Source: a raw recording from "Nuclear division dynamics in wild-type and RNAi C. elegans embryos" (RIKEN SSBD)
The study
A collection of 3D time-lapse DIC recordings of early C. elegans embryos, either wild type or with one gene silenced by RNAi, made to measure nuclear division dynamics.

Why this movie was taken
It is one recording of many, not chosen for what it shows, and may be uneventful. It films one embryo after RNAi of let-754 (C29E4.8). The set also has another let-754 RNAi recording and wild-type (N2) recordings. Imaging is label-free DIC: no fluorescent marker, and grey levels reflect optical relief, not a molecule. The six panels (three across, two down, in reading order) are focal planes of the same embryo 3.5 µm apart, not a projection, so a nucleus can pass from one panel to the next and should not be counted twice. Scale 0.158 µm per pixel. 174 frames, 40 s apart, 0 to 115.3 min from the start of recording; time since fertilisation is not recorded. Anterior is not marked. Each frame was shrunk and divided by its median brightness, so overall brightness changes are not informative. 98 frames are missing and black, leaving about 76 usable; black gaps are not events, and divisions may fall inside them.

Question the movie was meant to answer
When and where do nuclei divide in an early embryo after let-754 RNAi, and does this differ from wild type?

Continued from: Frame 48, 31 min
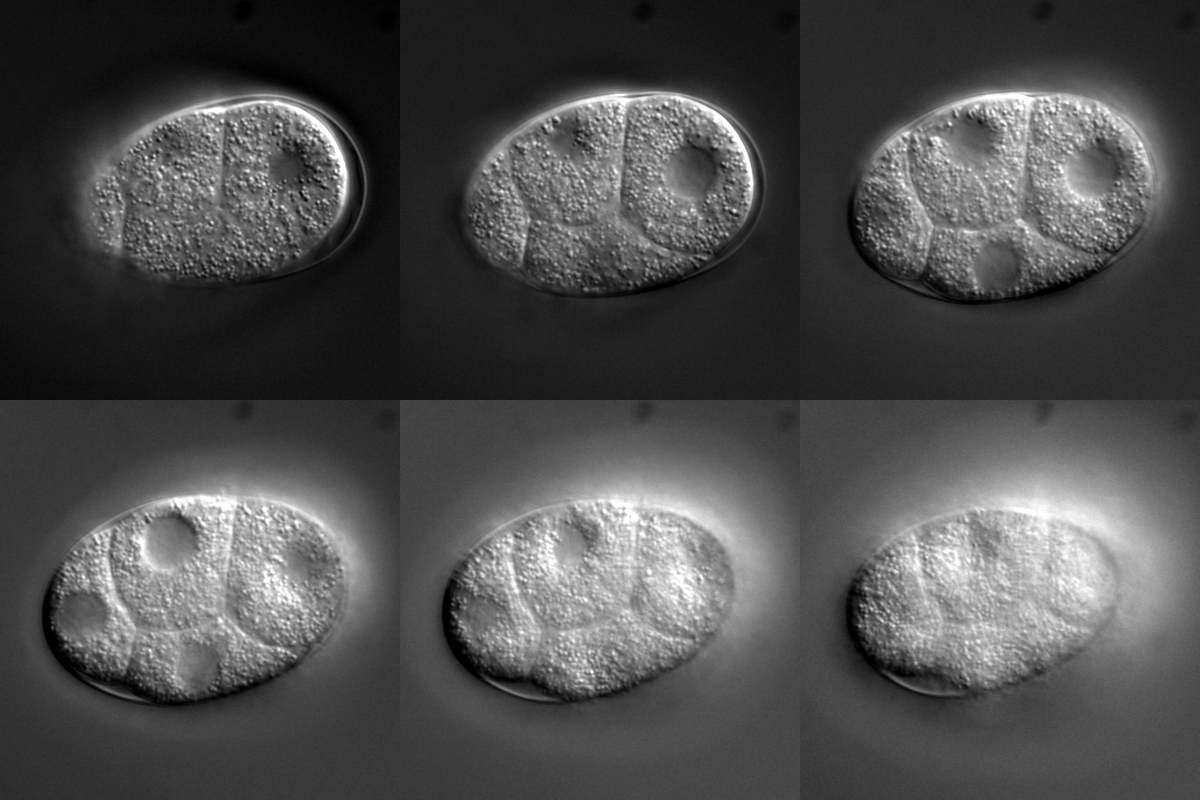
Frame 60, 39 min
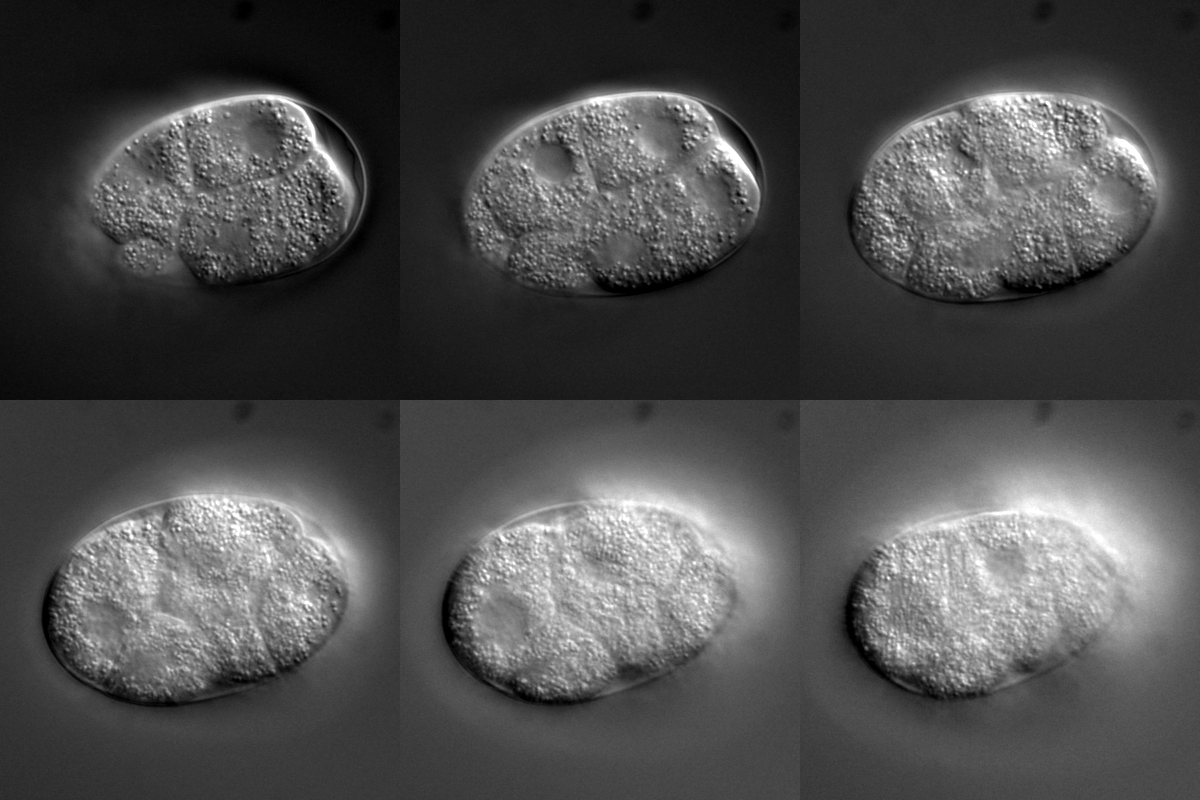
The embryo has passed through its next round of mitoses, and probably now has seven cells. The AB cells led: at 32 min ABa and ABp still had crisp nuclei, but by 33 min both outlines had softened while those of EMS and P2 stayed sharp, so AB was probably at the brink of envelope breakdown. The divisions themselves fell between 33 and 39 min.

ABa and ABp have each divided: four smooth AB nuclei lie in different planes, two dorsal in shallower planes, one in the deepest plane and one at the anterior end. These divisions ran largely through the depth of the embryo, as wild-type AB daughters do, and the sisters sit at different anterior-posterior levels, resembling the wild-type left-right skew. In other work, chiral cortical actomyosin flow drives that skew (PMC7394549); handedness remains uncertain without the focus direction.

EMS has also divided, probably into E behind and MS in front. A new ventral notch separates two cells, MS with a clear nucleus and E with a vaguer one. P2 seems undivided, its nucleus still visible at the posterior end, as expected for the slowest lineage. The small posterior-ventral profile is probably E's cap, though an early P2 daughter is possible.

The earlier rounding fits preparation for AB mitosis. AB entry near 33-34 min also matches a wild-type recording of this set.

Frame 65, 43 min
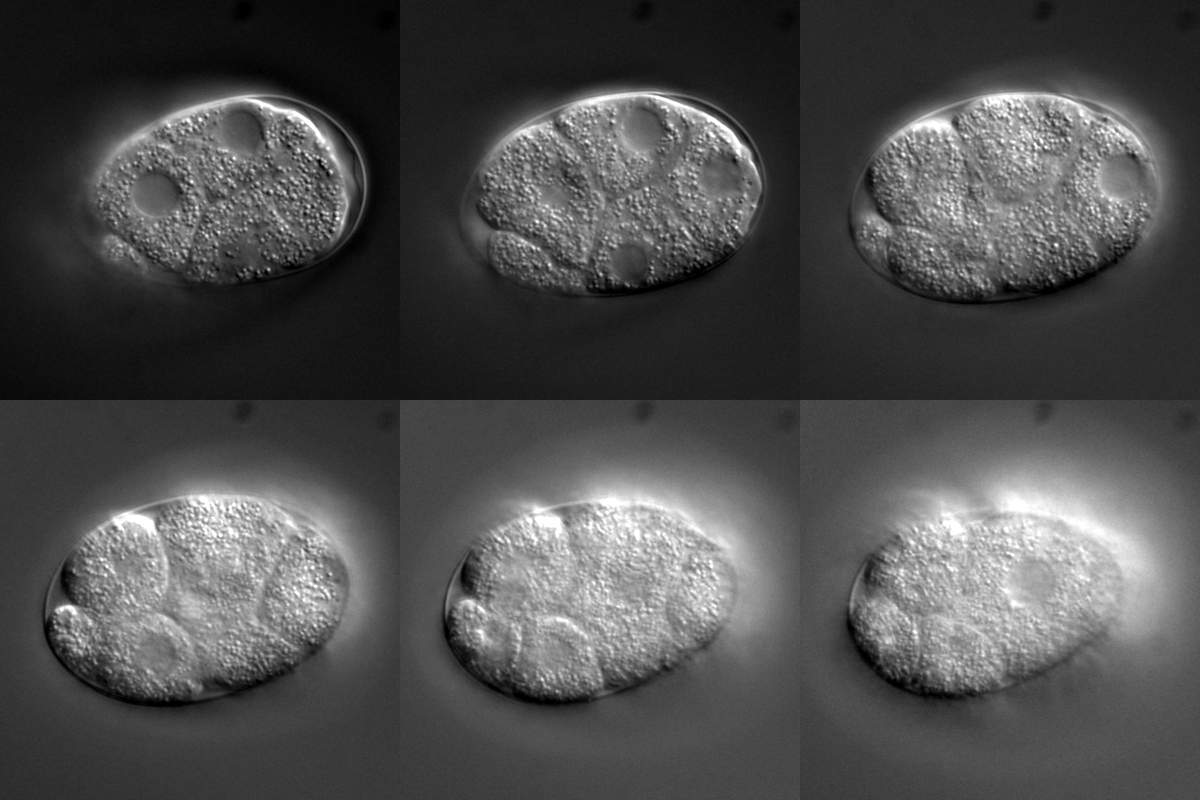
P2 has divided, bringing the embryo to its eight-cell stage, while its other cells are mostly in interphase. At 39-40 min P2 still occupied the posterior end as one cell, with a clear area that had become less sharply bounded. By 43 min new boundaries split this region into a larger dorsal cell, probably C, and a small posterior cell beside E, probably P3. P2 therefore divided last, as in wild type. Known cortical polarity and an off-centre spindle probably explain the unequal cut, which normally concentrates germline determinants in P3. C and P3 bulge with gaps under the eggshell, consistent with cortical tension that has not yet relaxed after cytokinesis.

P2 being undivided at 39 min supports reading the small posterior-ventral profile then as E's cap. The four AB nuclei have become larger and clearer, MS's is distinct, and E's is now recognisable, so nuclear growth still works. Lineage order and daughter sizes remain wild-type-like after let-754 RNAi.

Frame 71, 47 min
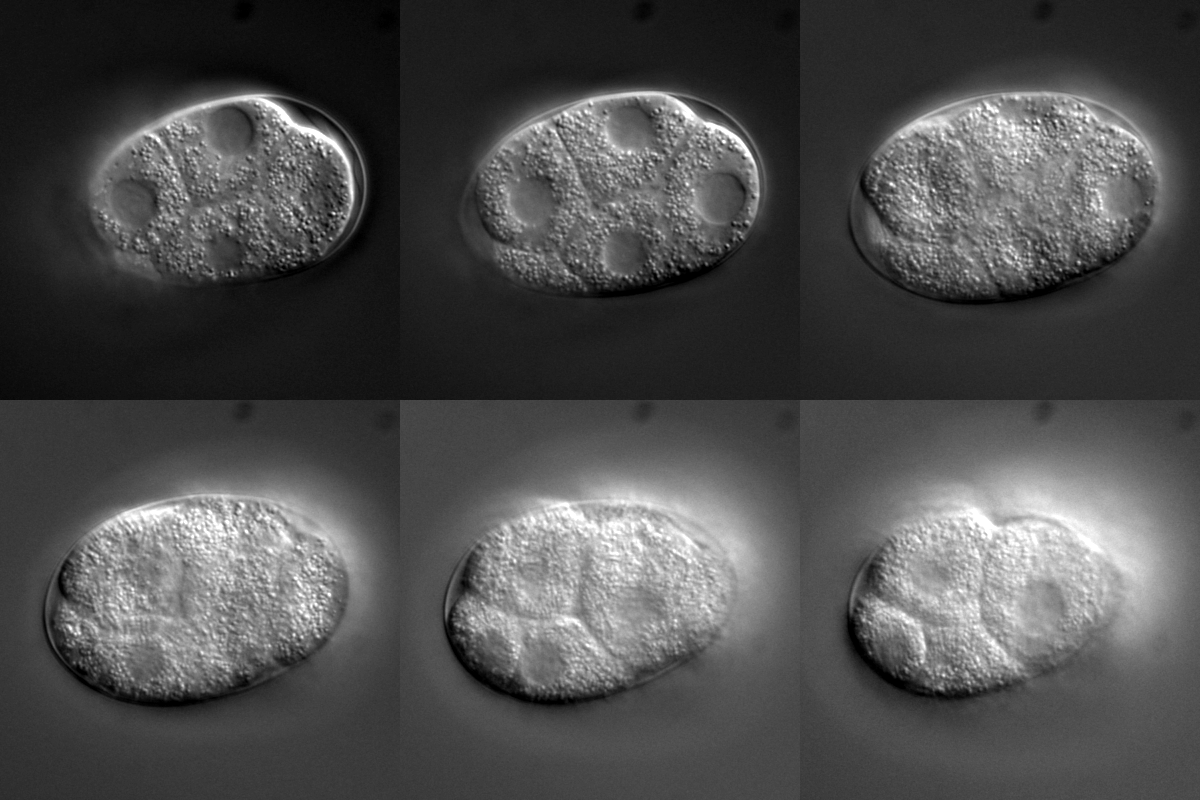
The embryo remains at eight cells. It is in late interphase, with the AB cells probably approaching their next mitosis. Their four nuclei have enlarged and stay sharply outlined, so none has visibly broken down its envelope. The posterior AB nucleus has moved farther toward its end and into the next deeper plane. MS's nucleus now also reaches the shallowest plane; these opposite shifts argue against focus drift, but nuclear growth, centrosome-driven positioning or a slight roll could all contribute.

P2's daughters are recovering from cytokinesis. C has lost the gap beneath the eggshell and shows a clear nuclear area in deeper planes, so its nucleus is re-forming. P3 recedes from the middle planes and appears as a small rounded cell in the deepest one, beside C and E; its nucleus is unclear.

New notches separate the anterior and dorsal AB cells, and C from the deep AB cell. Probably cortical tension is rising before AB mitosis, as before the last round. let-754 RNAi still produces no obvious defect.

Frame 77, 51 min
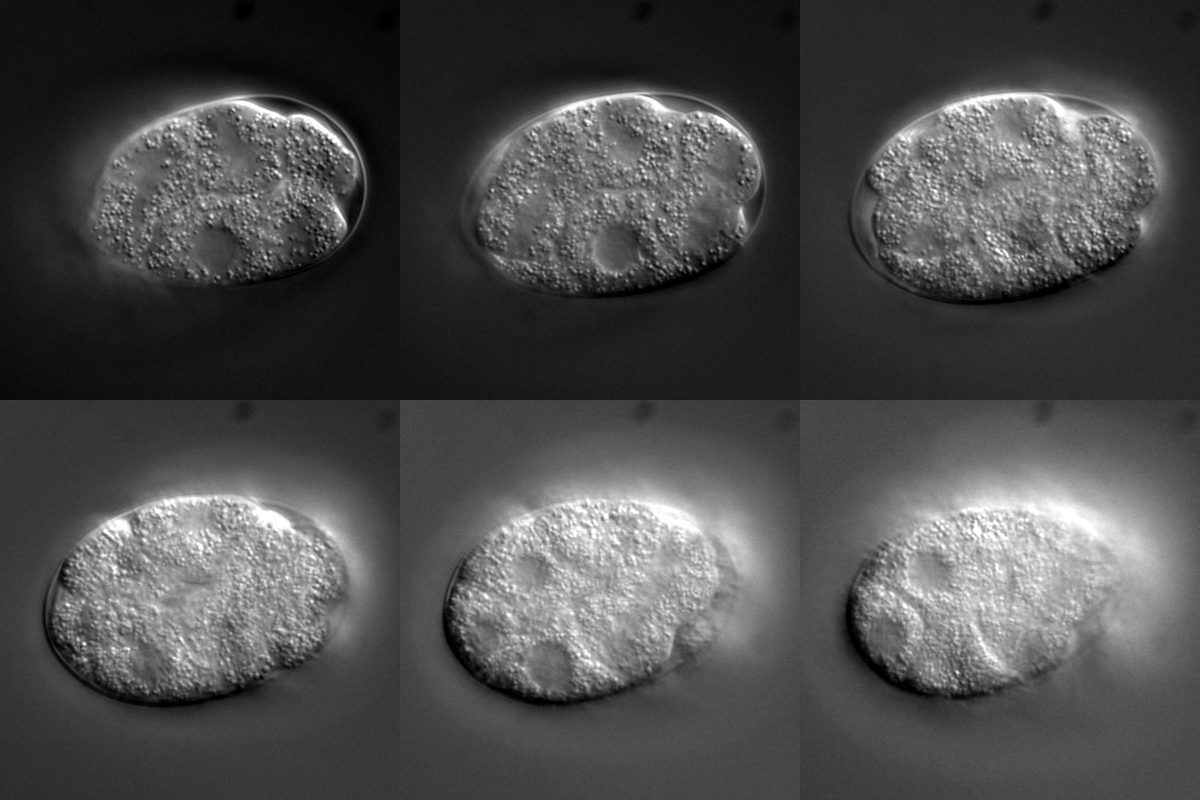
The AB lineage has entered its next mitosis as a near-synchronous group, while the other cells stay in interphase. The anterior and posterior AB nuclei lose their sharp outlines first, at 48 min. The dorsal and deepest ones remain recognisable at 49 min, but by 51 min no AB cell has a distinct nucleus, so envelope breakdown was probably staggered by only a minute or so.

The anterior AB cell is now in cytokinesis: a new cleft opens at its outer surface, between two bulges pulling away from the eggshell. Actomyosin constriction across the anaphase spindle probably drives it. Broad clear areas in the posterior and dorsal cells suggest spindles or asters, but complete partitions cannot be traced, so twelve cells cannot be confirmed.

MS and E keep sharply bounded nuclei, C's remains recognisable, and P3 shows a clear nuclear area from 49 min, completing its rebuilding. This AB lead matches the wild-type order, with no obvious let-754 RNAi delay or arrest.

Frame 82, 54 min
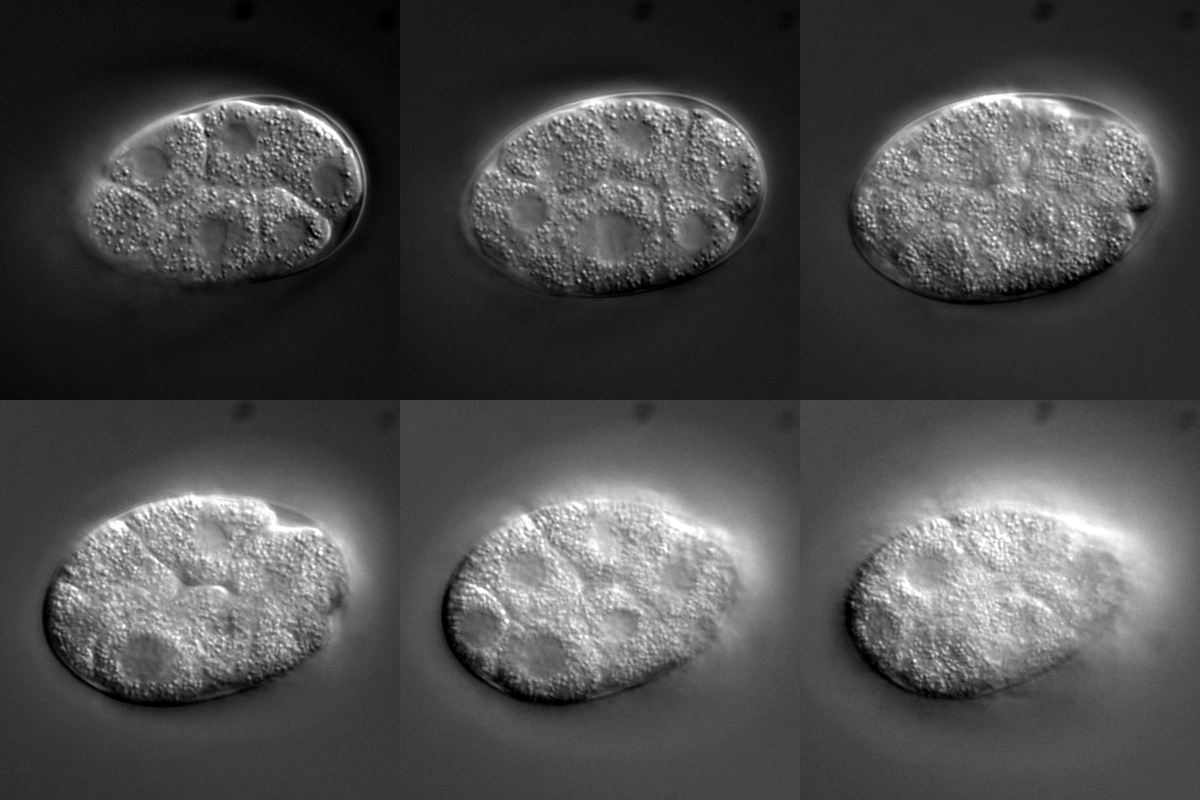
The AB lineage has completed its fourth round, so the embryo reaches the twelve-cell stage, while MS enters mitosis. At 52 min partitions cross the dividing AB cells, and small clear areas reappear in several daughters. By 54 min eight smooth AB nuclei can be traced: five in shallow planes, three in deeper ones. They form four plausible sister pairs, at the anterior end, dorsally, posteriorly and on the deep side. Rebuilding nuclei within about three minutes of AB's envelope breakdown indicates rapid mitotic exit, as in wild type.

MS's nucleus, still round and sharp at 52 min, is now a broad, ill-defined clear zone crossed by a streaky band, probably a spindle after envelope breakdown. E keeps a large round nucleus, and C and P3 remain in interphase. This order, AB then MS ahead of E, fits wild type.

A small gap opens among the central cells; it may be the early blastocoel. let-754 RNAi still shows no obvious delay.

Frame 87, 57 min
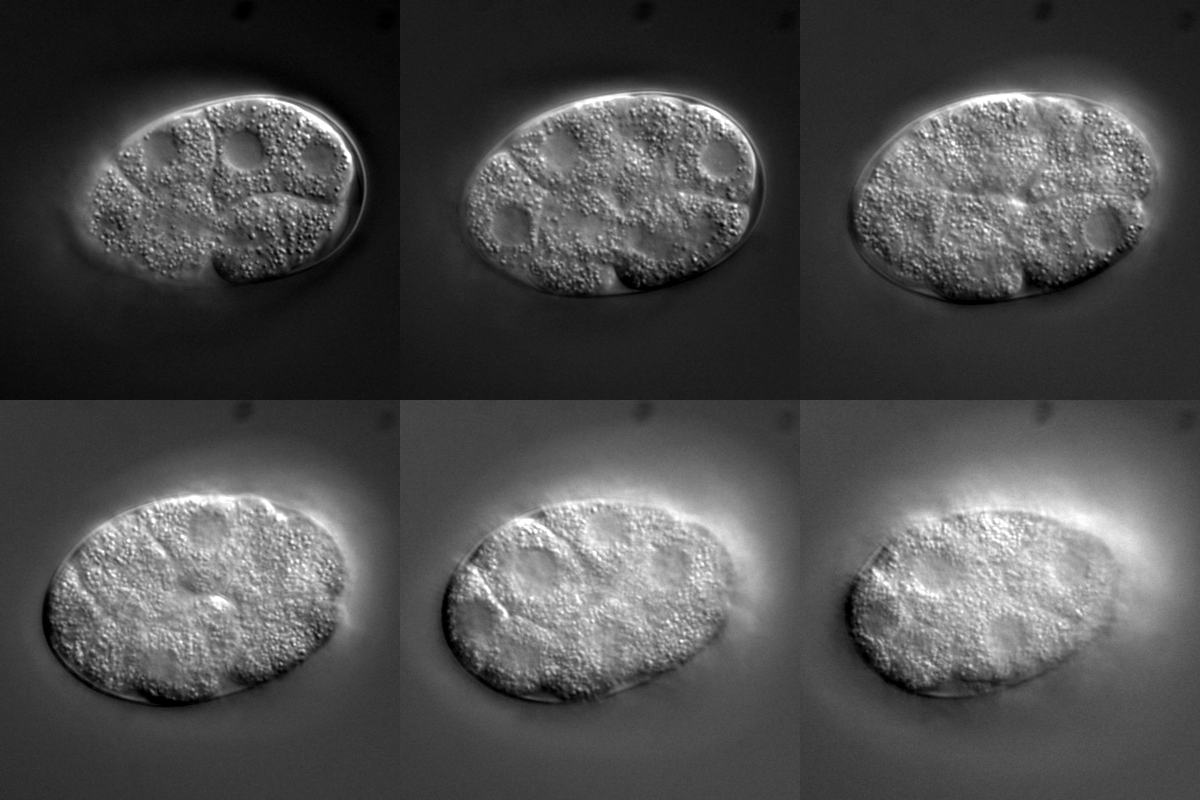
MS has moved into anaphase and cytokinesis, and E is entering mitosis a few minutes behind it. MS's broad spindle zone persists at 55 min. By 57 min it is replaced by an elongated pale region along the anterior-posterior axis, with a deep ventral notch beside it in the three shallower planes. This is probably an actomyosin furrow separating MSa from MSp, though an MS-AB contact could also open there and no complete partition is traceable. The neighbouring anterior-ventral AB nucleus shifts deeper, probably because elongating MS displaces its cell.

E's nucleus stays round at 55 min but is only a vague clear area by 57 min, suggesting envelope breakdown. C and P3 remain in interphase, with C's nucleus enlarged. This MS-then-E order fits wild type.

The AB daughters are in interphase with large, sharp nuclei, and the dorsal notch between them has nearly closed as they flatten together. The central gap persists, though narrowed, supporting an early blastocoel. No let-754 RNAi delay is obvious.

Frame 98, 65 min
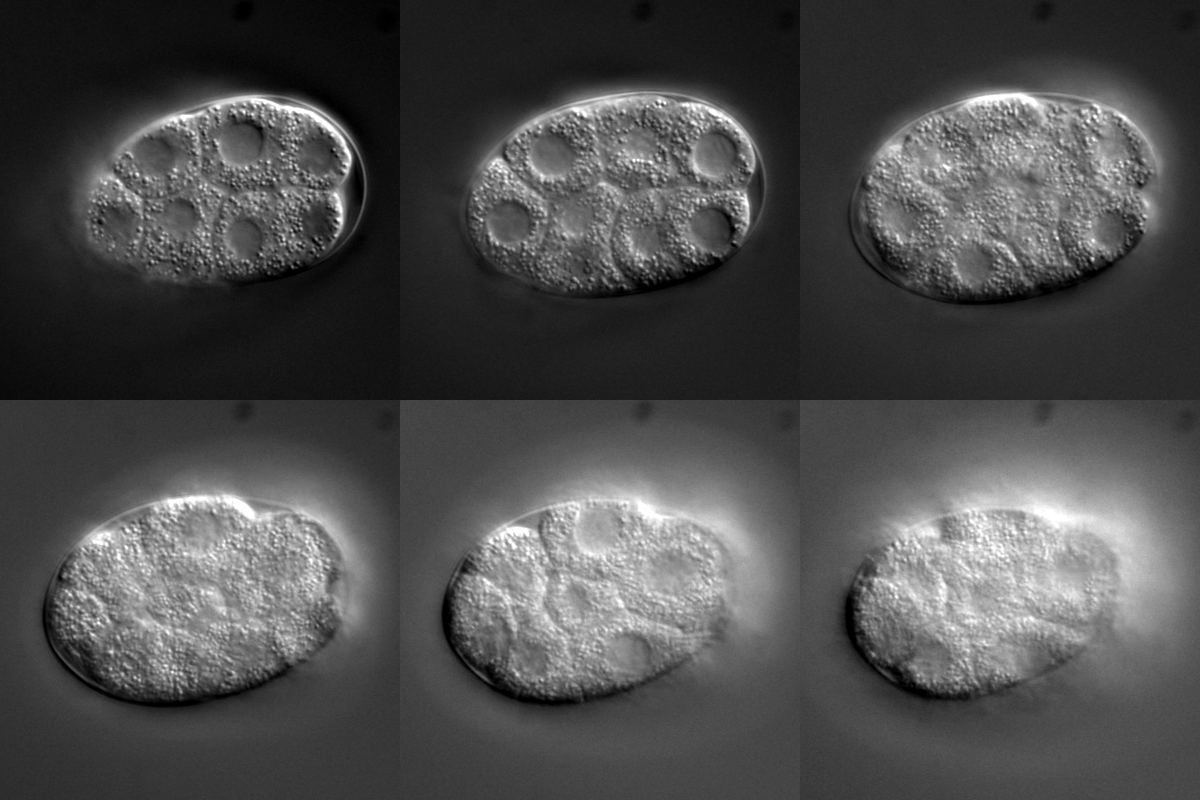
MS, E and C have all divided, in that order, and P3 is now entering mitosis, giving an embryo of about 15 cells. A partition separates MSa from MSp by 60 min, with small clear areas re-forming in each. Both hold sharp, enlarged nuclei by 65 min, confirming that MS was in anaphase at 57 min. E's daughters follow closely: by 60-61 min two ventral nuclei have re-formed at different depths, one beside P3, probably Ep, and one farther forward, probably Ea.

C loses its round nucleus by 60 min. At 60-61 min an elongated, granule-free band lies along the anterior-posterior axis of the cell, probably its spindle. By 65-66 min a fresh membrane crosses it, with a nucleus re-forming on each side, so both C daughters can be recognised.

P3 still has a clear nucleus at 61 min, but by 65 min the nucleus is lost and the cell bulges as a granular, rounded body into a neighbouring plane, which fits mitotic entry better than a focus shift. This MS, E, C, P3 sequence matches wild type.

The AB nuclei have enlarged without dividing, while notches reopen dorsally and anteriorly. Probably cortical tension is rising before the next AB round. let-754 RNAi shows no obvious arrest.

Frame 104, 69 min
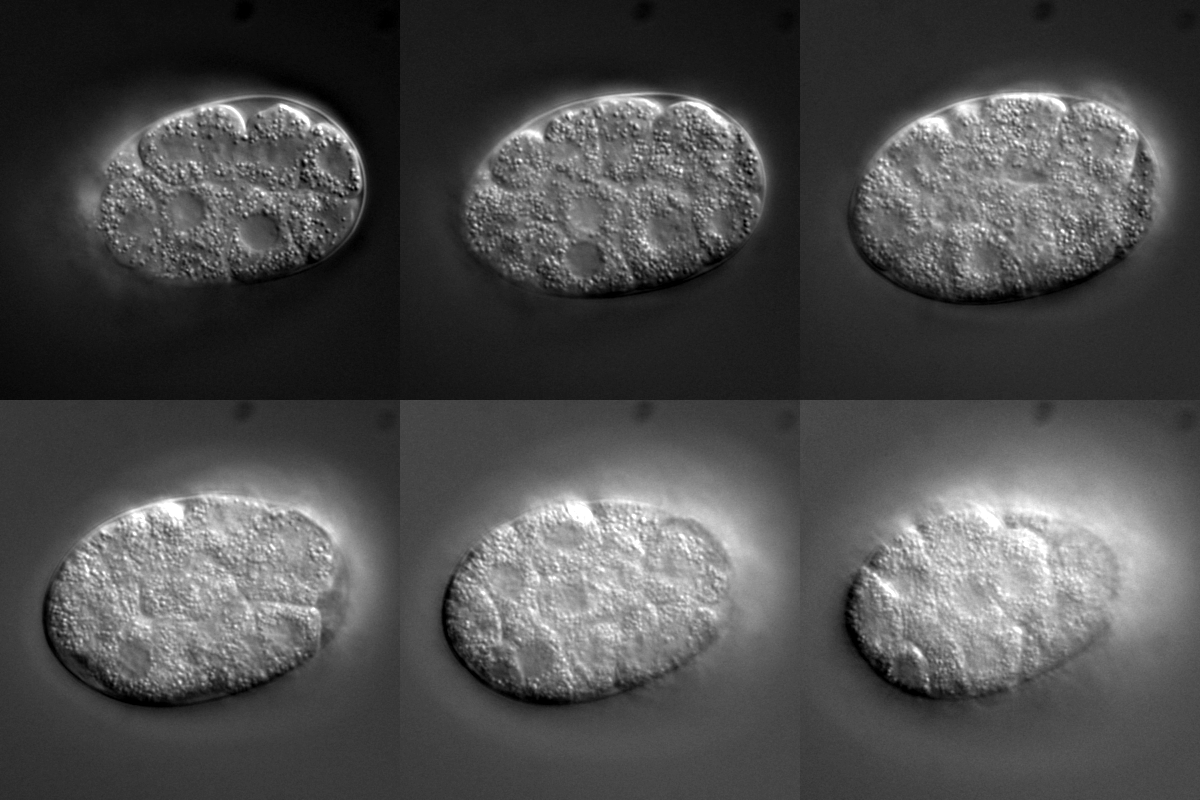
The AB lineage has entered its next mitosis, its fifth round, while P3 finishes dividing and the MS daughters stay in interphase. The dorsal, posterior-dorsal and one anterior AB nucleus lose their sharp outlines by about 66-67 min, while the anterior-ventral one remains clear at 67 min. By 69 min it too is indistinct, so envelope breakdown appears staggered by a minute or two.

One dorsal AB cell is now probably in late anaphase or early cytokinesis. It has stretched along the anterior-posterior axis around a long granule-free band, probably its spindle, and a deep notch cuts its outer surface. Rounded bulges elsewhere on the dorsal side suggest that other AB cells are dividing too. The anterior gap has closed, probably as elongating cells push their neighbours against the eggshell.

At the posterior end two rounded cells have replaced P3 in the deepest planes, the smaller one ventral, beside a presumed E daughter. They are probably D and P4, the cut that separates the last somatic founder from the germline founder. In other work every P-lineage division is unequal, through an off-centre spindle (PMC5571195).

MSa, MSp, the C daughters and the E daughters keep nuclei. The AB bulging at 65 min fits preparation for this mitosis. AB envelope breakdown recurs after roughly 18 min, the same interval as in wild-type recordings of this set, so let-754 RNAi shows no delay here.

